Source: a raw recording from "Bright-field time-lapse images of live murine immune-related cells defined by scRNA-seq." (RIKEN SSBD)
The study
The depositors filmed single live mouse cells in bright field, then isolated each with an automated cell picker and profiled it by single-cell RNA sequencing, which gave its type. One set covers three cell lines (T cell, leukemia, hematopoietic progenitor); the other covers primary peripheral blood mononuclear cells (CD4+ T, CD8+ T and B cells).

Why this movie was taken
It is one recording of many in the primary blood set, pairing live images with a sequencing-based cell type. This cell was assigned CD4+ T. Greyscale transmitted light, Nikon Ti2-E inverted microscope, 20x objective, one focal plane; there is no fluorescent marker, and brightness is optical contrast that depends on focus. 30 frames, 1 min apart, 0 to 29 min; 32 x 32 µm field, enlarged 4x to 0.08 µm per pixel, with fixed contrast and no frames dropped or averaged. The crop appears to be re-centred on the cell in each frame (inferred), so travel across the dish cannot be read. No treatment, stimulus or control is recorded; medium, temperature and substrate are unknown. The recording was not chosen for what it shows and may be uneventful.

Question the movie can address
What do the shape, size, outline and internal texture of this cell look like over 29 min, and do they change?

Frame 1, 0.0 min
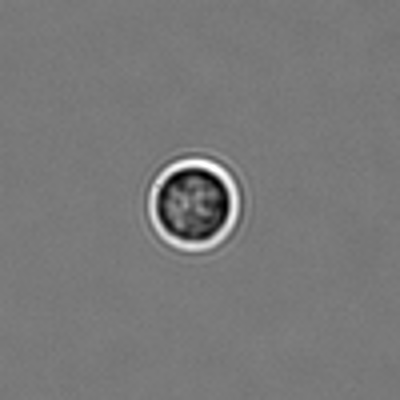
This is a single mouse CD4+ T cell from blood, an identity that comes from sequencing after filming, because a resting T cell and a B cell look much alike in bright field. In resting lymphocytes generally, a large nucleus packed with condensed chromatin nearly fills the cell, leaving a thin shell of cytoplasm with a few mitochondria. Beneath the membrane, an actin cortex under myosin tension, linked to the membrane by ERM proteins, holds the cell round and supports short microvilli. Chemokine or antigen-receptor signals, or an adhesive surface, can break that symmetry, so the cell polarises, pushes out an actin-rich front and crawls or spreads. No stimulus is recorded here, so the movie asks only whether this cell holds its form or remodels over half an hour.

At the start the cell is round and unpolarised, roughly 6–7 µm across, in the range for a small, non-blasting lymphocyte. Its smooth edge shows no lamellipodium, uropod or bleb, and the unbroken outline suggests an intact membrane, though bright field cannot prove viability. The mottled interior probably combines clumped chromatin with overlying organelles, but focus also shapes this pattern. A tiny notch on one flank of the rim could be a small surface projection or attached particle; one frame cannot decide.

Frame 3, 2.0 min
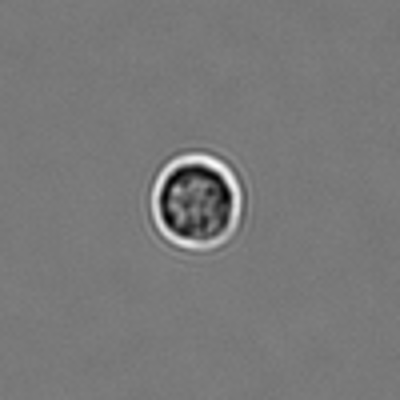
The T cell keeps its size and stays unpolarised, but its outline loosens slightly from a near-perfect circle. Shallow flattened stretches appear at 1 min and are clearer at 2 min, when the cell is about 7% longer than wide. No front, tail or bleb forms, so this is at most a gentle deformation. Small local imbalances in actomyosin tension could produce it, as could a not-quite-spherical cell turning to show another profile.

The interior mottling rearranges within each minute. Condensed chromatin domains in resting lymphocytes generally hold their positions over minutes, so wholesale chromatin remodelling is unlikely. Movement of the nucleus or whole cell, mitochondria and vesicles shifting in the thin cytoplasm, or focus drift are likelier. The rim notch stays within about 10° of its first position at 1 min, which argues against a large in-plane spin in that first minute. By 2 min it is no longer visible; it may have retracted, detached or turned out of focus.

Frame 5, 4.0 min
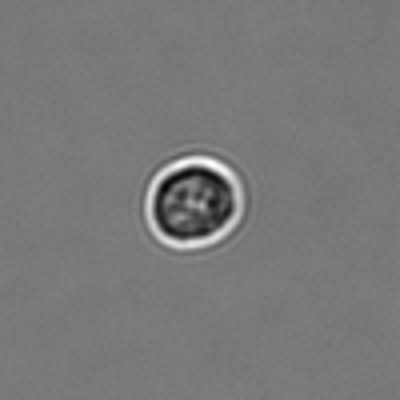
The T cell's cortex now yields more clearly: after nearly rounding up at 3 min, with only a blunt corner on one side, the cell becomes a flat-sided oval by 4 min, roughly a tenth longer than wide. The long axis also differs from the slight elongation at 2 min, so the cell has not kept extending in one direction, as it would if a stable front and rear were forming. It lengthens without narrowing, so its projected area rises by about 7%. A brief flattening of the cell, or a tilt that shows a broader profile, could do this without any gain in volume. No lamellipodium, uropod or bleb appears.

A dark patch near one flank and a bright patch beside it seem to keep their relative places from 3 to 4 min. If they are the same structures, a large tumble is less likely, which favours real deformation over a turning, non-spherical cell. Shifting actomyosin tension probably reshapes the cortex, with the stiff nucleus limiting how far it can bend. The rest of the texture still changes, so rotation or focus drift cannot be excluded.

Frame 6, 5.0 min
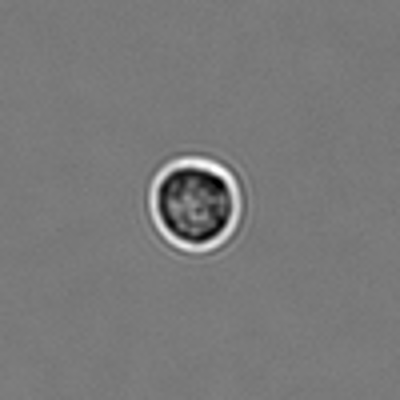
The T cell gives up its oval shape within a minute and becomes rounder, so the deformation at 4 min was reversible and did not lead into polarisation. The cell narrows along its former long axis, its projected area falls back by about 6%, and it is now only about 6% longer in a perpendicular direction, with a blunt shoulder and a slightly pointed opposite side. No lamellipodium, uropod or bleb appears. Cortical tension probably pulls the cell back toward a sphere while small local imbalances leave these corners. A T-cell cortex can act this fast: in mouse cytotoxic T cells depleted of Arp3, blebs are drawn back in about half a minute (PMC7028084). The loss of area means the cell also regained height or tilted back.

The dark and bright patches that paired up from 3 to 4 min can no longer be matched, and a finer mottling with a small dark spot replaces them. This weakens the earlier case against turning: a slightly irregular cell rolling to show another face could change both outline and texture. Organelle movement or a focus shift could also contribute.

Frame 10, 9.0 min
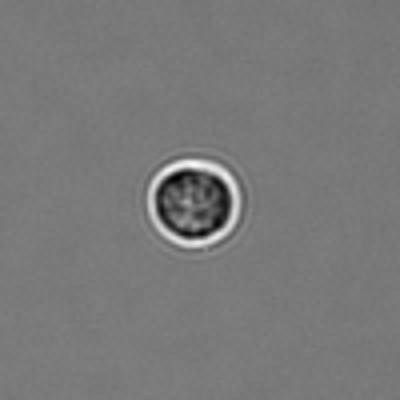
The T cell stays unpolarised and passes through small, short-lived departures from a circle. Its shoulder at 5 min gives way to a flattened stretch on another flank at 6 min. It is slightly elongated at 7 min and almost circular at 8 min. By 9 min its upper flank flattens and it is roughly 6–10% longer than wide, along an axis roughly perpendicular to that of 7 min. These changes do not build on one another, and overall size stays about the same, so there is no sign of sustained swelling, shrinkage or spreading. Cortical tension probably keeps restoring the round form while weak actomyosin fluctuations or slight turning alter its profile.

The interior pattern is rearranged every minute, far more than the outline. A nearly round cell rolling on a weakly adhesive surface could do this, since rotation would change the texture but barely the edge; organelle movement and focus drift remain possible. A tiny speck beside the rim at 9 min could be a surface projection or an attached particle, and cannot be linked to the early notch.

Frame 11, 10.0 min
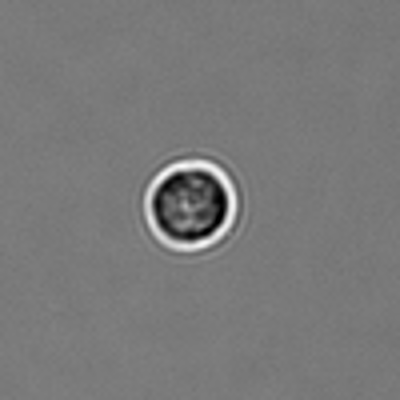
The T cell probably turned in place over this minute rather than reorganising its contents. The whole interior pattern, with its bright central spot and two dark patches beside it, reappears turned counterclockwise by about 15–20°, a match well beyond what unrelated moments of this cell give. A faint speck at the rim also sits further round in the same direction, but by about 40°. If it is the 9 min speck, the surface moved further than the contents, as could happen if the cell tilted as it turned or the nucleus lagged behind the membrane; it could also be a different speck.

This is the clearest support so far for the turning suggested earlier, though nuclear rotation inside a quieter cell cannot be told apart from it by texture alone. A weakly attached lymphocyte could be turned passively by fluid motion; active cortical forces are less likely without visible protrusions. The cell is rounder again, about 5–6% longer than wide, with faint flattening on opposite flanks, similar size and no polarised front or rear, consistent with sustained cortical tension.

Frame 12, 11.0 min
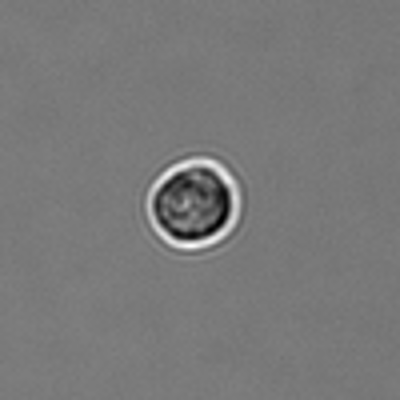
The T cell's cortex gives way locally this minute. The nearly circular outline becomes blunt-cornered, with flattened stretches on two adjoining flanks meeting at a rounded shoulder and a milder flattening on another flank. Its width and height stay within a few percent of before, so the cell has been reshaped without clear swelling or spreading.

Several interior landmarks seem to hold their places from 10 to 11 min: the bright near-central spot, a dark patch beside it and a bright patch close to the shoulder. If these matches are right, the turning inferred over the last minute largely paused, and a new profile rolling into view explains this outline less well. Uneven actomyosin tension, or a weak, patchy hold on the dish, probably bent the cortex instead, though slight tilting or a focus change could account for the remaining texture differences.

The rim speck is no longer visible, so it cannot test the rotation further. The shoulder has no thin, spreading edge, and no uropod has formed, so this is not yet polarisation.

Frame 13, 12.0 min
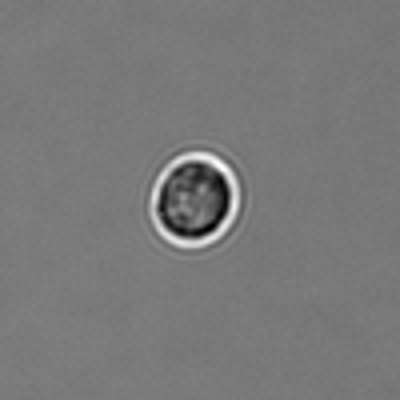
The T cell's cortex relaxes its blunt corners, and the cell settles into a smooth oval, roughly a tenth longer than wide. The sharp shoulder of 11 min is rounded off. Lengthening on one axis is matched by narrowing across it, so the projected area is about unchanged, which points to a change of shape or of viewing angle rather than swelling or spreading. Cortical tension probably smoothed the sharper bends while an uneven, whole-cell imbalance remained, giving an oval about as long for its width as the brief one at 4 min, but without the rise in area seen then.

The long axis also swings counterclockwise by about 30–35°, and the 11 min outline turned by that much fits the new one far better than if it had stayed still. The interior allows a turn of the same size but does not prove it: two bright spots now lie on either side of the centre, and part of the interior looks smoother. So the cell probably resumed its turning, with some real reshaping on top, and a tilt or focus shift remains possible. Neither end of the oval has formed a lamellipodium or uropod, so elongation alone does not show polarisation.

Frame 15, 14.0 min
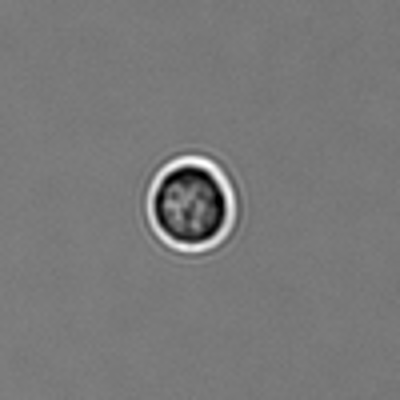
The T cell stays mildly elongated for these two minutes, longer than its earlier brief ovals, but it still does not polarise. Its long axis swings counterclockwise by about 35°, while length, width and projected area change little. At 13 min one flank flattens almost to a straight line. By 14 min a longer, gently flattened stretch lies further round in the same direction as the axis swing.

Axis and flattening therefore move round together, and turning the outline by 15–20° each minute accounts for most of its change. The simplest reading is a slightly irregular cell that turns slowly while it holds its shape, perhaps nudged by fluid or pivoting on a patchy contact with the dish; a wave of uneven actomyosin tension moving round the cortex could look the same. The interior landmarks cannot be matched securely, so they do not decide this, and tilting could contribute. The broader dark rim at 14 min suggests a focus or height change, so it should not be read as cortical thickening. Neither end becomes a lamellipodium or uropod.

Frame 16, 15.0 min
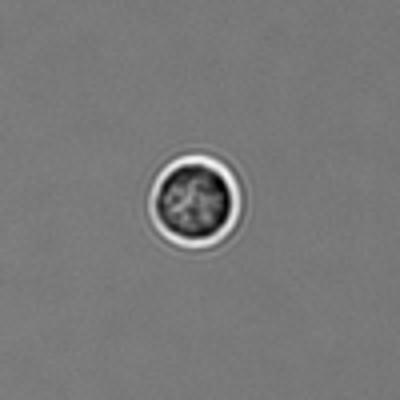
The T cell's cortex recoils from the mild elongation of 12–14 min, and the cell rounds up to within a few percent of a circle. It shortens along its former long axis and widens across it, leaving the projected area about unchanged, and the flattened flank now curves outward. The elongation therefore relaxed, as the earlier ovals did, without polarising. Cortical tension, probably with recoil of the stiff nucleus, could restore this form within a minute.

The interior matches better than in recent minutes: a dark spot near one flank, another below the centre and a dark patch opposite seem to persist. Some landmarks sit slightly counterclockwise of before, by perhaps 10–20°, so the cell may have turned a little. If these matches hold, a large tumble is unlikely and real reshaping is favoured, though a slight tilt could contribute. No lamellipodium, uropod or bleb appears.

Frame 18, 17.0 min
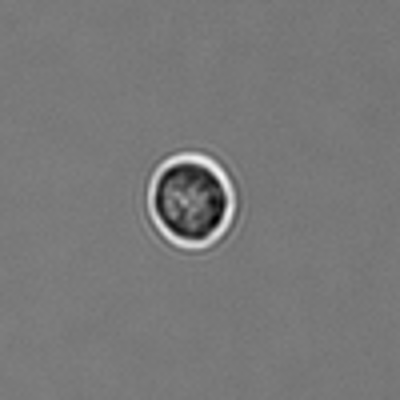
The T cell stays quiet for a minute and then deforms again. From 15 to 16 min it lengthens only slightly, and the dark spots near one flank and below the centre seem to hold their relative places. These structures can therefore apparently last at least a minute, which suggests that the wholesale texture changes at other times owe more to turning, tilting or focus than to constant internal churning.

By 17 min the cell is a lopsided oval, roughly a tenth longer than wide. Two flattened flanks meet at a blunt corner, with another blunt bend at one end. It has narrowed with little change in length, so this is no spreading; the slightly smaller profile could reflect tilt or height. Uneven cortical tension probably bends these flanks, but the dark spots can no longer be matched, so turning may contribute. The corner carries no lamellipodium or bleb, and no uropod appears.

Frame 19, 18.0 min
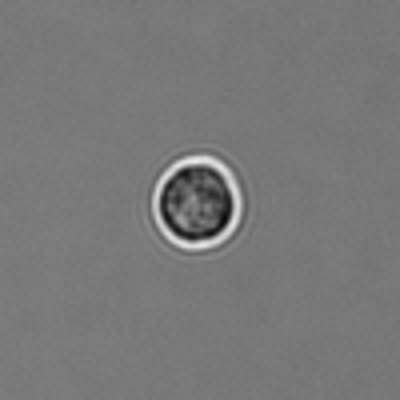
The T cell's cortex partly relaxes the lopsided oval of 17 min, as it did after the earlier ovals, leaving the cell only about 5–7% longer than wide. It widens slightly and shortens slightly. The lower blunt corner softens and its adjoining flank bulges back out, while the opposite, upper flank stays flattened below a blunt shoulder. Cortical tension probably smooths the sharpest bends within a minute, and a weaker local imbalance, or patchy contact with the dish, could keep the one flank flat.

That flank holds nearly its former place, which mildly argues against a large in-plane turn. However, the dark spot near the edge at 17 min is no longer in place, and separate dark patches now lie on both sides of the centre. A tilt, organelle movement or a focus shift therefore remains possible. The projected area barely changes, and no lamellipodium, uropod or bleb forms, so the cell remains unpolarised.

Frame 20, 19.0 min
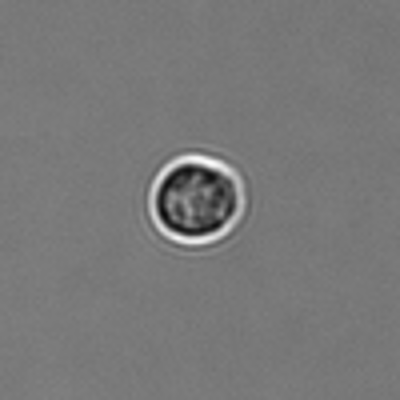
The T cell pushes out a broad, blunt bulge on one flank, its most localised shape change so far. The upper flank that was flat at 18 min is now longer, tilted and almost straight where it meets the bulge, and the lower flank beside the bulge is also slightly flattened. The cell is roughly a tenth longer than wide, along an axis about 70° from that at 18 min, and its projected area rises by only 3–4%, too little to claim swelling or spreading.

Over the bulge the bright rim and the dark band inside it are both weaker than around the rest of the cell. That would fit cytoplasm displaced past the nucleus into a thinner, lower-contrast region where the cortex is weaker, perhaps a low bleb or an early protrusion. A tilt that puts this edge at another height could look similar, and the interior landmarks again match poorly. There is no thin spreading sheet and no uropod, so one frame does not establish polarisation; persistence or rapid recoil would help distinguish these.

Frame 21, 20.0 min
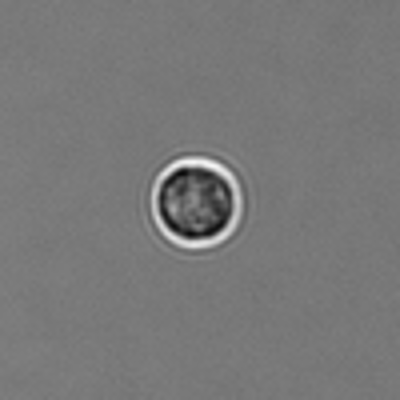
The T cell loses its bulge within a minute and returns to an almost circular outline, so the bulge was not the start of a stable front. The cell shortens by about 5% along the bulge's axis, with little change across it. The upper flank curves outward again, with only a trace of flattening. The projected area falls by 3–4%, back to about its usual value, which argues against swelling or spreading at 19 min.

Rapid recoil fits a low bleb or a brief, abortive protrusion. In other cells, blebs commonly retract within a minute or two as a new actin cortex forms beneath the membrane and is pulled in (PMC4632591); in mouse cytotoxic T cells depleted of Arp3 this takes about half a minute (PMC7028084). The dark inner band is more continuous where the bulge was, as expected if the edge rounded up, but it does not show cortex repair directly. The interior landmarks match poorly again, so the bulge may instead have tilted out of profile.

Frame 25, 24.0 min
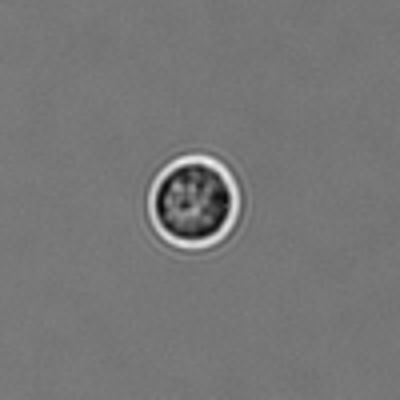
The T cell keeps cycling between mild deformation and rounding. It is about 5–6% longer than wide at 21 min. At 22 min it is blunt-cornered with a flattened upper flank and elongated by about 7%. It is rounder at 23 and 24 min, within about 4–5% of a circle, although the slight long axis at 23 min lies roughly perpendicular to that at 22 min. No lamellipodium, uropod or bleb forms, and the small area changes show no sustained trend. Cortical tension probably keeps reversing small imbalances.

From 20 to 21 min the whole interior pattern turns counterclockwise by about 20–25° and slides slightly toward the flank whose rim has weakened. This is the best match of any minute so far, so turning, with a slight tilt or roll, explains that change better than churning of the contents. A dark spot near one flank at 22 min may be the one that lies closer to the centre by 24 min, while a dark zone stays along the opposite flank. Slow rolling or organelle movement could explain this, but these matches are uncertain.

At 21 min one flank has a weak rim and dark band without a clear bulge. That contrast at 19 min is therefore poor evidence for a thinned cytoplasm or weak cortex; tilt or edge height may explain it.

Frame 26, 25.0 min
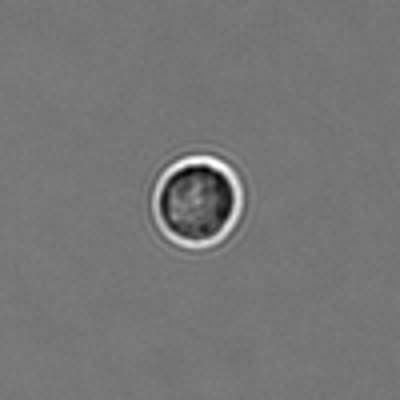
The T cell stays close to round, and its cortex gives way only slightly. The lower flank on the side of the persistent dark zone flattens, and the top becomes a little blunter. Length, width and projected area change by no more than a few percent, within the range of earlier fluctuations, and there is no lamellipodium, uropod or bleb. A small imbalance in cortical tension could produce this, as could a slight tilt.

The interior changes more than the outline. The dark spot near the centre is no longer visible, the mottling is softer, and a small dark spot now lies near the lower edge. These are probably not one structure: the move would cover several tenths of the cell's width in a minute, while the broad dark zone stays on the same flank, reaching a little lower. Rolling that carried the central spot out of focus is likelier than organelle transport, and the rim's new unevenness, stronger at the top, also fits a tilt or height change.

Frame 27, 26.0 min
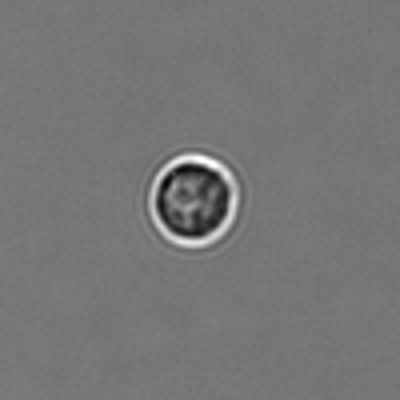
The T cell keeps its mildly deformed, unpolarised form. The upper flank on the side of the former dark zone flattens below a blunt shoulder, the lower flank on that side stays slightly flat, and the cell is still only about 5% longer than wide. Size is essentially unchanged, and no lamellipodium, uropod or bleb forms. A small imbalance in cortical tension could flatten this flank, though a slight tilt could too.

The interior sharpens into several distinct dark patches separated by brighter channels. Two of them, on either side of the upper centre, roughly match fainter patches at 25 min, so a focus or height change may have brought out existing structures, probably chromatin clumps or organelles, rather than the cell making new ones. The broad dark zone along the flank has weakened, and the dark band is now stronger on the opposite upper side. That zone was therefore probably not a fixed cytoplasmic structure, or it has rolled out of focus.

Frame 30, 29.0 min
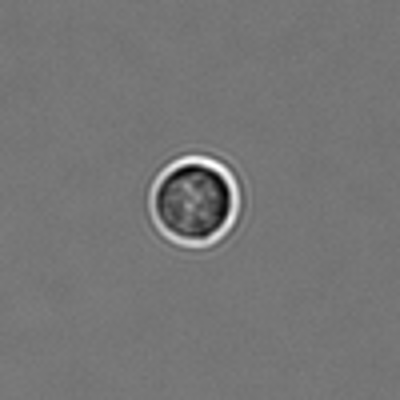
The T cell ends the recording as it began: small, rounded and unpolarised. At 27 min it makes one more oval, roughly a tenth longer than wide, along an axis about 60° from that of 26 min. It loses about half of this by 28 min as one lower flank flattens beside a blunt side, and by 29 min it is nearly circular, with a short flat stretch left on that flank. Cortical tension probably reverses each small imbalance, though tilting could contribute.

The interior pattern probably turns clockwise by about 30° from 26 to 27 min and, less clearly, by another 15–20° by 28 min, opposite to earlier inferred turns, which suits passive rocking better than steady rotation. The outline does not follow: its axis swings about twice as far as the contents in the first minute and hardly turns in the second. The cortex was therefore probably reshaped, or the nucleus turned within it, rather than a rigid oval simply spinning. By 29 min the interior is finer and fainter, more likely a focus or tilt change than chromatin dispersal.

Across 29 min, size shows no sustained trend and no lamellipodium or uropod appears. This fits a resting T cell, but cannot establish its activation state.

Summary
This mouse CD4+ T cell stays small, rounded and unpolarised for 29 min while its outline flexes slightly. In resting lymphocytes generally, an actin cortex under myosin tension wraps a large, stiff nucleus and a thin shell of cytoplasm, and the cell polarises when chemokine, antigen or adhesion signals break that symmetry. Here the cell is round at 0 min, a flat-sided oval about a tenth longer than wide at 4 min, and rounder by 5 min. It elongates again at 12–14 min, while its outline probably turns slowly, and recovers by 15 min; a lopsided oval at 17 min relaxes partly by 18 min. A blunt bulge appears at 19 min and is gone at 20 min. Milder deformations follow, with one more oval at 27 min, until the cell is nearly circular at 29 min. Cortical tension probably reverses small force imbalances, though turning or tilting of a slightly irregular cell could contribute. The interior pattern changes faster than the outline, probably mostly through turning, tilting or focus. Other T cells filmed in the same set (two CD4+, one CD8+) repeatedly stretch and push out protrusions, so remaining round is not a feature of every T cell in these recordings.

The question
The movie answers the question clearly for outline, but only partly for size and internal texture. The cell is about 6–7 µm across, with a smooth edge that is nearly circular at 0, 8, 15, 20 and 29 min. Its outline does change, by roughly a tenth in length over width (4, 12, 17 and 27 min), but each deformation relaxes at least partly and no lamellipodium or uropod appears. Projected area rises briefly by about 7% at 4 min and otherwise shows no sustained trend; true volume cannot be measured from one focal plane. The mottled interior changes nearly every minute and is finer and fainter at 29 min, but bright field cannot fully separate chromatin or organelle movement from rotation, tilt or focus. Activation state remains unknown.

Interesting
1. The cell deforms repeatedly, yet recovers within one to a few minutes (4–5, 12–15, 17–18, 27–29 min). This could reflect fluctuating actomyosin tension opposed by cortical and nuclear elasticity. From 14 to 15 min the same interior pattern persists while the outline rounds up, which favours real reshaping there. Confidence is moderate that some deformation is real and low that myosin drives it. Faster z-stacks with labelled membrane, with and without a myosin inhibitor, would test this.

2. The cell, or its nucleus, turns back and forth: the interior pattern moves counterclockwise by about 15–25° at 9–10, 14–15 and 20–21 min, and probably clockwise at 26–28 min. Weak adhesion and fluid motion could explain this. Confidence is moderate for the counterclockwise turns, lower for the clockwise ones, and low for the cause. At 9–10 and 26–28 min the surface and the contents do not seem to turn by the same amount, so the nucleus may slip inside the cell. Tracking surface beads and a nuclear dye, on adhesive versus non-adhesive dishes and beside fixed cells, would test it.

3. The 19 min bulge vanishes by 20 min. It could be a low bleb, an abortive protrusion or a tilted profile. Confidence in any one is low. Imaging membrane and F-actin every second or two would help: a bleb should start without cortical actin, as in Arp3-depleted mouse T cells (PMC7028084), an actin-driven protrusion with it.

